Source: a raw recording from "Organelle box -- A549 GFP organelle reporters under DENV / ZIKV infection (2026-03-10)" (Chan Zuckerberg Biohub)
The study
Live A549 human lung adenocarcinoma cells, each well carrying one GFP-tagged organelle marker, were imaged in 3D every 6 h on a spinning-disk confocal in two uninfected wells, a Dengue-virus well and a Zika-virus well.

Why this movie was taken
It is one field of many in a systematic collection of organelle reporters under infection, and was not chosen for what it shows. For this marker there are 16 Zika fields (well D2), 16 Dengue fields (C2) and 31 uninfected fields (A2, B2). Left panel: GFP-tagged H2BC21, a chromatin marker, as a maximum projection that may not span the cells' whole depth. Right panel: label-free phase of the same field, one plane, reconstructed from brightfield. Four frames, at 0, 6, 12 and 18 h after the first; filming began a few hours after virus was added, exact delay and dose not given. Scale 0.353 µm per pixel. GFP is shown with gamma 0.7 and fixed contrast; the brightest parts can saturate. No bleaching, drift or focus correction was added. No channel reports which cells are infected, and cells can move, divide or detach unseen between frames. Fields of one well may overlap and are not independent replicates.

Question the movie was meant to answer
Do chromatin, nuclear shape, cell number or cell appearance change over 18 h in a Zika-virus-treated well, and if so how, compared with uninfected and Dengue wells?

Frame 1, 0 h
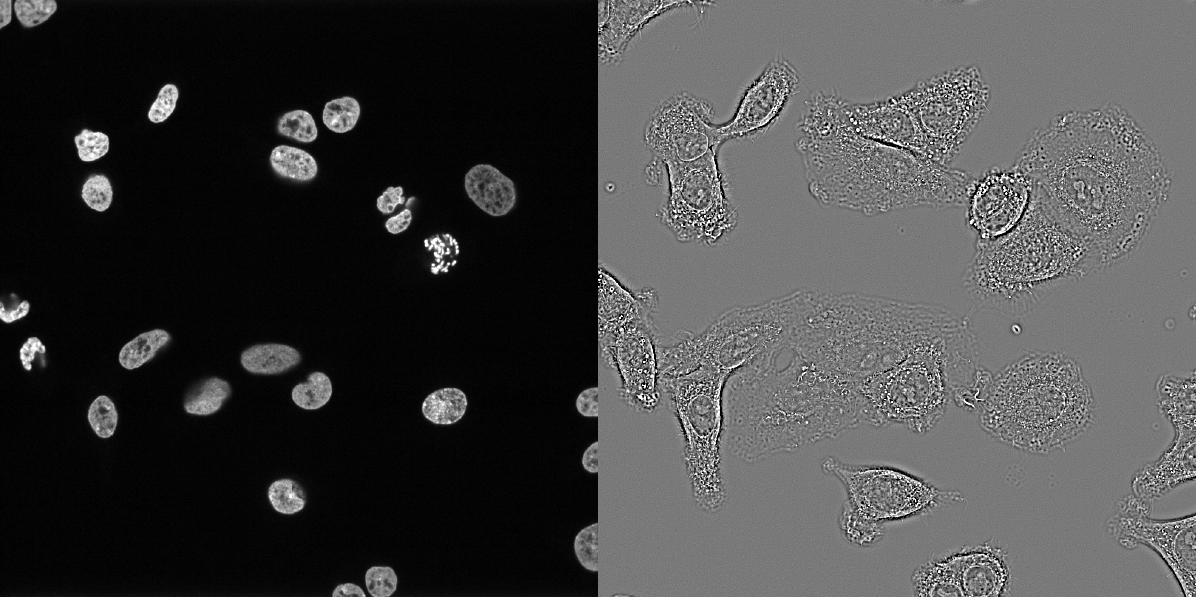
These A549 lung carcinoma cells carry GFP on H2BC21, a core histone H2B around which DNA is wound in nucleosomes, so the signal reports where chromatin lies and how tightly it is packed. In interphase, chromatin fills the nucleus but is sparse in nucleoli; at mitosis it condenses into chromosomes. Zika virus is an RNA virus that replicates on ER membranes in the cytoplasm, so any nuclear effect would probably be indirect, through stress, cell-cycle disturbance, death, or crowding by the replication compartments and microtubule cage that gather beside the nucleus in infected A549 cells (PMC13288479). The experiment asks whether such changes appear over 18 h.

Now the culture is sparse, attached and already dividing. Most nuclei are in interphase, smooth and oval with dark nucleolar gaps. A broad, flat cell has the largest nucleus, about 260 µm² against roughly 150 µm² for its neighbours, but a dim one, so it may be flattened rather than polyploid. Beside it, a cell that is still spread holds chromatin resolved into many separate, short, dense bodies, which fits chromosomes condensing in prophase or prometaphase better than dying fragments. Two neighbouring cells at the left edge hold compact crescents of chromatin, probably sisters leaving mitosis. A rounded cell contains two small, lobed nuclei that already show nucleolar gaps, probably newborn daughters, with a faint fragment that may be a lagging chromosome or micronucleus. One nucleus is indented, but uninfected A549 nuclei can vary this way too, so infection cannot be inferred.

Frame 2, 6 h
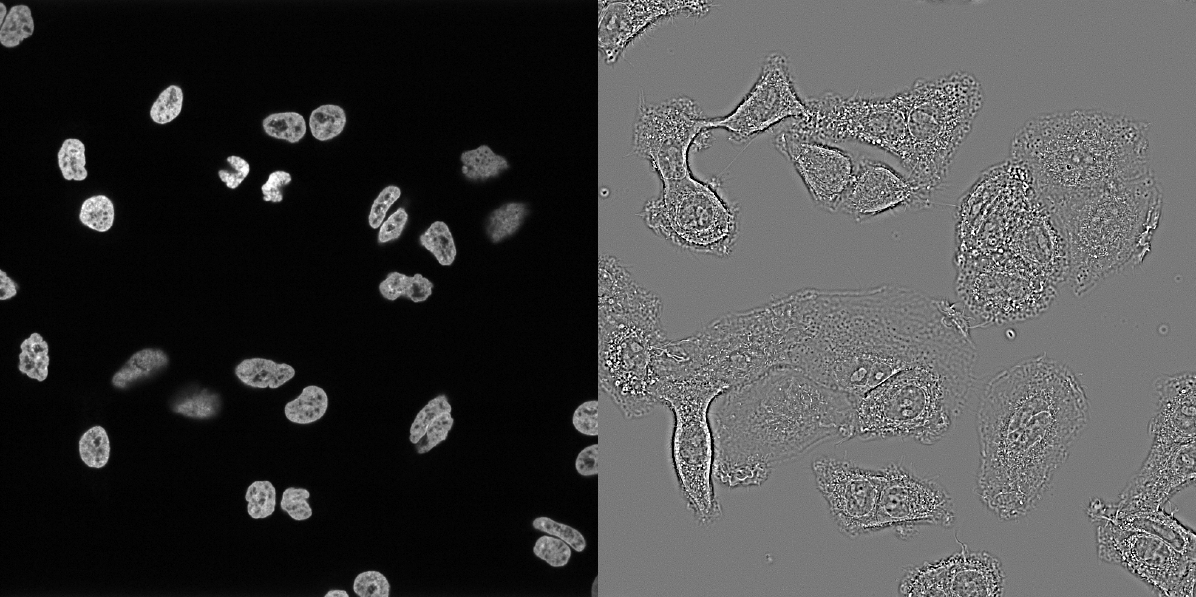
The culture is proliferating: about five nuclei in the field have been replaced by pairs in these six hours, and no cell clearly died. The nucleus near the bottom centre is now two nuclei in adjoining cells. The large, dim nucleus is replaced by two irregular ones of about 150 µm² each in two flat cells, so that cell could still divide; they are partly out of focus, which exaggerates their dimness. A smooth nucleus in a flat cell has given way to two small, bright, curved nuclei of just under 100 µm² in neighbouring cells, whose H2B-marked chromatin is still compact, as is typical soon after anaphase.

The cells that were in or leaving mitosis completed it. The rounded cell's two lobed nuclei have become smooth, elongated and larger, and a decondensed nucleus lies where the left-edge crescent was. The cell with condensed chromosomes is probably now two cells, one with a deeply lobed nucleus.

In another broad, flat cell, one rounded nucleus has become two apposed bodies, each with its own outline and no cell border seen between them. They are probably two nuclei in one cell, which would suggest failed cytokinesis, although a deep fold is not excluded. Lobing may follow imperfect nuclear reassembly, but nothing here ties it to Zika.

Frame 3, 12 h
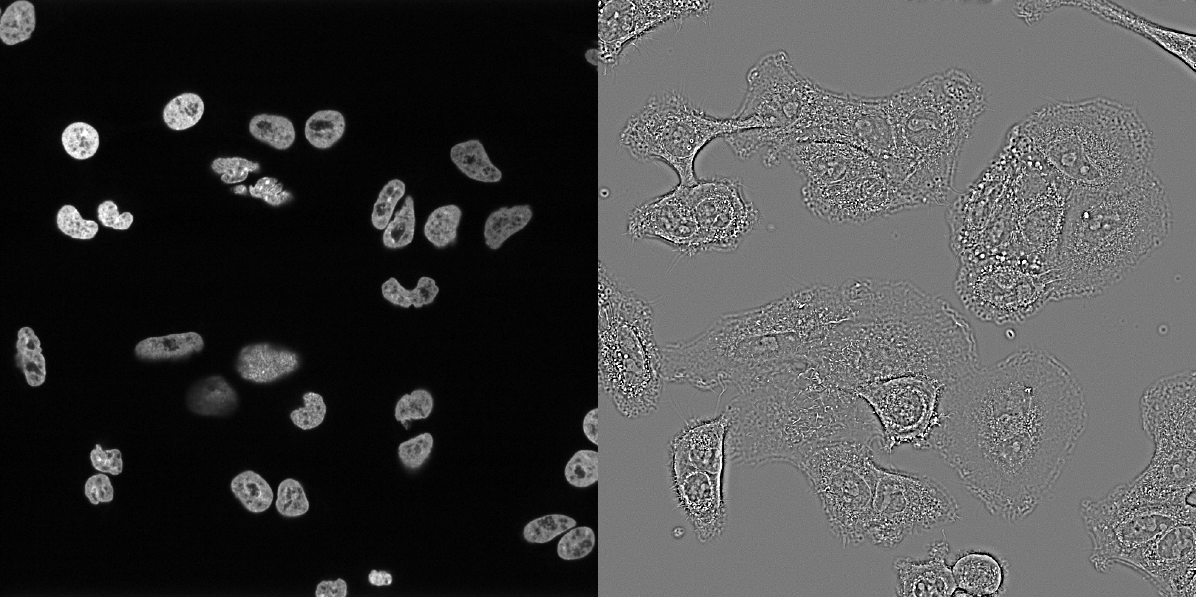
The cells keep dividing, and some of the new nuclei are strikingly lobed. Near the left edge, single nuclei in two cells have probably given way to daughter pairs, one bean-shaped and the other smaller and lobed. The bottom-centre daughters are now larger and smoother, as expected as chromatin decondenses, and the two daughters of the large, dim nucleus have also grown. By contrast, the bright curved pair has spread its H2B-marked chromatin yet stayed furrowed, with a small separate body that is probably a micronucleus. Lagging chromosomes could leave this in a chromosomally unstable tumour line, though early nuclear fragmentation remains possible.

The cleft nucleus is now two separated nuclei within one broad, flat cell, favouring a binucleate cell and failed cytokinesis over a fold. Two other nuclei have become more deeply notched, perhaps pressed by organelles or cytoskeleton; one of them lies in a cell that has pulled in and rounded partly up.

At the bottom edge, a cell has rounded up smoothly around a small, dense block of chromatin of about 50 µm², a third of an ordinary nucleus. Its unblebbed surface and compact plate fit metaphase better than death. Uninfected fields are needed before attributing any of this to Zika.

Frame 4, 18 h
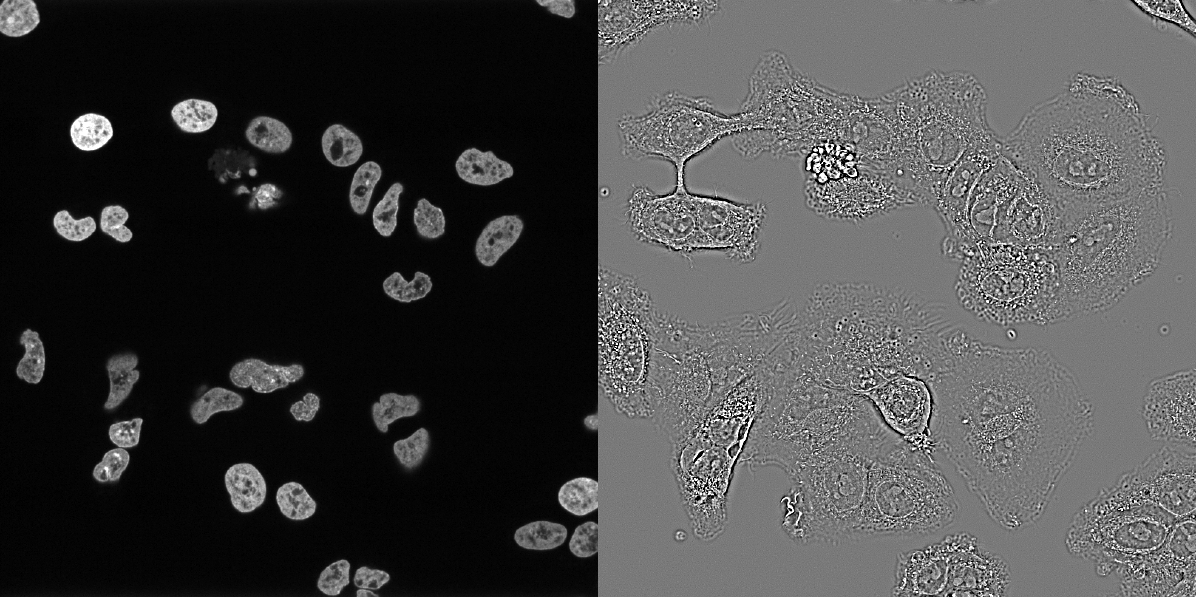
Cell death now appears beside continued proliferation. In one of the two cells with furrowed nuclei, the nucleus has lost most of its H2B signal, leaving a faint remnant with small dense round bodies, and the cell surface has broken into a cluster of blebs, which fits apoptosis. Its neighbour's nucleus has shrunk into bright, ragged clumps and is probably also dying, although that cell is still spread. This strengthens the fragmentation reading at 12 h, though a faulty mitosis may have come first. Zika can trigger apoptosis, but ordinary A549 cultures kept their confluence for six days after low-dose infection, whereas cells lacking the RNA sensor RIG-I died (PMC7349056); mitotic catastrophe is therefore a serious alternative.

The rounded cell at the bottom edge was probably in mitosis: it has flattened, and interphase nuclei lie there.

Elsewhere, the notched nucleus in the contracted cell has crumpled from about 130 to 90 µm² and lost nearly half its signal, a sign of stress or early death, unless part of it now lies above the imaged depth. The lobed daughter pair near the left edge keeps its chromatin, but clear, vacuole-like spaces have opened beside the nuclei. Nuclei of the flat cells at the centre-left are bent and lobed; at least one has bent since 12 h, while another was too blurred then to date its change. The two daughters of the large, dim nucleus have instead grown to about 210 µm² each with clear nucleoli. The binucleate cell keeps both nuclei, now more indented. Damage is therefore patchy, and this field alone cannot attribute it to Zika.

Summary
In these A549 cells, H2BC21-GFP follows chromatin as it condenses for mitosis and then spreads in the daughter nuclei. At 0 h most nuclei were in interphase; one cell held condensing chromosomes, and several compact, lobed nuclei were probably newly divided. By 6 h about five nuclei had been replaced by pairs, including the large dim one, whose daughters went on growing to 18 h. One of these pairs lay pressed together in a single broad cell and had separated within it by 12 h, which fits failed cytokinesis. Two further pairs had appeared by 12 h, while one pair formed by 6 h stayed furrowed beside a probable micronucleus. A rounded cell at the bottom edge, probably in metaphase at 12 h, had flattened by 18 h. Also at 18 h, chromatin in one furrowed cell was a faint remnant under a blebbing surface, probably apoptosis, and its sister's chromatin was ragged and clumped. Another nucleus, in a contracted cell, shrank from about 170 µm² at 6 h to 90 µm² at 18 h, and one daughter pair gained vacuole-like spaces beside its nuclei. Many nuclei stayed smooth with clear nucleoli. The culture therefore kept proliferating, with patchy nuclear damage and late, local death.

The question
The movie answers it partly. Within this field, chromatin, nuclear shape and cell appearance change. Visible nuclei rise from about 26 at 0 h to 32–33 at 6 h and about 34 afterwards, counting edge nuclei and degenerating ones, so division outweighs loss, although cells crossing the border make this approximate. Notched or touching nuclear outlines rise from about 18% to 42% between 0 and 18 h, but three uninfected fields go from 15% to 48%, 0% to 8% and 26% to 24% by the same measure, and they also contain lobed nuclei, micronuclei and mitoses. Nuclear shape here is therefore not distinguishable from control variation. A blebbing cell with collapsing chromatin at 18 h was seen in this field and in a second Zika field, and not in the three uninfected fields, though one of those had small chromatin fragments at 18 h; this is suggestive but far too few cells to be a difference. The one Dengue field examined is dim and blurred at 18 h and cannot be compared at that time. No signal identifies infected cells, so Zika is not shown to cause any of this, and six-hour gaps hide most mitoses and the order of events.

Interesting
First, the two degenerating nuclei at 18 h were probably sisters, since they appeared as a bright pair by 6 h in place of one smooth nucleus. A shared faulty mitosis or inherited stress could explain this; infection of both is another possibility. In infected neural progenitors, Zika raised the rate of micronuclei and of progeny death after division (PMC5180086), so the two causes need not be separate. I am moderately sure of the kinship, less of the cause. Imaging every 5–10 minutes with a caspase reporter and later viral envelope staining would test it.

Second, the binucleate cell kept both nuclei from at least 12 h, probably from 6 h, to 18 h without visible death. It could be a route to polyploidy in this tumour line. I am fairly confident it is binucleate, but the failed cytokinesis was unseen. A membrane marker and lineage tracking across all wells would show whether virus raises its frequency.

Third, one nucleus lobed at 6 h stayed U-shaped at 12 and 18 h, so indentation need not lead quickly to death. In A549 cells Zika replication sites gather on one side of the nucleus within a microtubule cage (PMC13288479), which might press on nuclei, but poor post-mitotic reassembly is equally plausible. Staining for double-stranded RNA, ER and lamin, with blinded scoring against uninfected fields, could separate these.

